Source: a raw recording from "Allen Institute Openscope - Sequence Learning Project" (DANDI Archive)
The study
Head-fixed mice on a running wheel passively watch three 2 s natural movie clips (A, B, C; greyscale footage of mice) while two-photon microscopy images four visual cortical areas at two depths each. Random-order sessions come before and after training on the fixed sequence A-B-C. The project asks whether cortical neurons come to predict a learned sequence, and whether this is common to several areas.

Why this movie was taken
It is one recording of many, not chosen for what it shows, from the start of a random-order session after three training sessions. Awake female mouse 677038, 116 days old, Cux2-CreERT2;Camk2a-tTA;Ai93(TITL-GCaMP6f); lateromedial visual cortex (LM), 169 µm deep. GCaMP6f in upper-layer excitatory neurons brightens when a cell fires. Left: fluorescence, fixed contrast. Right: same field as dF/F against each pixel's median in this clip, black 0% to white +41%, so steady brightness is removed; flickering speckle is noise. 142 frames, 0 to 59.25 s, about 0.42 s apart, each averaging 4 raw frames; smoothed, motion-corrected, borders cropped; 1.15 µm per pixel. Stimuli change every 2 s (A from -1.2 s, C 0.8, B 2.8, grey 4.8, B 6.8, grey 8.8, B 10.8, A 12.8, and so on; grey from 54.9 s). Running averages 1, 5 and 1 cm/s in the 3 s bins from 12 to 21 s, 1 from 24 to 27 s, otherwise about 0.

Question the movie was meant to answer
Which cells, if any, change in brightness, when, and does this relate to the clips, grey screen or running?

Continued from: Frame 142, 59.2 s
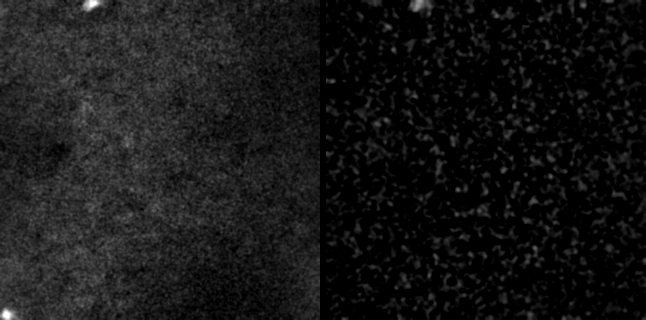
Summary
Layer 2/3 excitatory neurons in LM combine visual input from other areas with local activity and behavioural state. Here they fired sparsely, mostly in short bursts. GCaMP6f usually brightened within a frame or two and faded within about a second as calcium was cleared. Clip B repeatedly evoked a relay: a far-upper cell early, a candidate cell above the vessel shadow at about 1 s, and two lower-left cells late. The candidate answered seven of eight Bs and no other stimulus. Clip C drove other cells less reliably, and groups fired as it ended, at 37.0, 50.8 and 52.9 s.

The diffuse signal followed each clip. In B it rose about 4 to 5% and fell only after 1.4 s; in C it rose less and fell by 1.4 s; in A it rose briefly, then sank; in grey it stayed nearly flat. This is probably visually driven neuropil. Around running, from 12 to 21 s, about three cells were active per frame, against fewer than one otherwise. In the final grey, one top-edge cell fired strongly from 55.9 s.

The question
Yes, for the clips. The candidate rose by 16 to 52% in B at 3.8, 7.6, 11.8, 16.0, 28.2, 41.6 and 47.5 s, missing only the B at 52.9 s; in A, C and grey it never exceeded 3% in the same window. The late-B pair brightened at 4.6, 12.6, 28.6 and 48.7 s, among others. Early-C (1.3, 31.1, 35.3 s) and mid-C (36.1, 50.0 s) cells answered some Cs. No cell was reliably tied to A. The diffuse time course alone identified the stimulus in 26 of 29 presentations (about 25% by chance). It had similar clip profiles in two earlier recordings from this mouse, one made before training, but was weak in another mouse. Grey reduced firing without silencing it (10.4, 30.3 and 55.9 s). Running coincided with the busiest period and with one cell's sustained firing (13.4 to 21.9 s), but it was one slow episode, and the bin at 24 to 27 s was quiet. Learned prediction is untested: B followed A only twice (14.8 and 46.9 s), with no clear difference, and these cells were not tracked from before training.

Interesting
1. Cells fired early, about 1 s and late in B in a consistent order, at rest and while running. The population may represent moments within a clip. Confidence is high for the order, low for what feature drives it. Play B reversed or at another speed.

2. Groups fired around the end of C whether A, B or C came next, some beginning before the change. They could be responding to C's last images, to its offset, or anticipating the next item after the trained sequence's final clip. Confidence is moderate for the link to C, low for the cause. Freeze or extend C's ending, and compare with mice not trained on A-B-C.

3. In the last B the diffuse signal was normal while the candidate stayed silent. Input may be steadier than spiking, as neuropil in V1 is more reliable than cells (PMC5519560). Confidence is moderate. Test over many repeats with pupil size recorded.

4. The top-edge cell lit its dendrites at 56.3 s, and its soma stayed bright longer. Back-propagating spikes in an intense spontaneous burst could explain this, as could abnormal calcium handling from overexpression. I am fairly sure of the event, unsure of the cause. Image soma and dendrites faster with targeted electrophysiology.

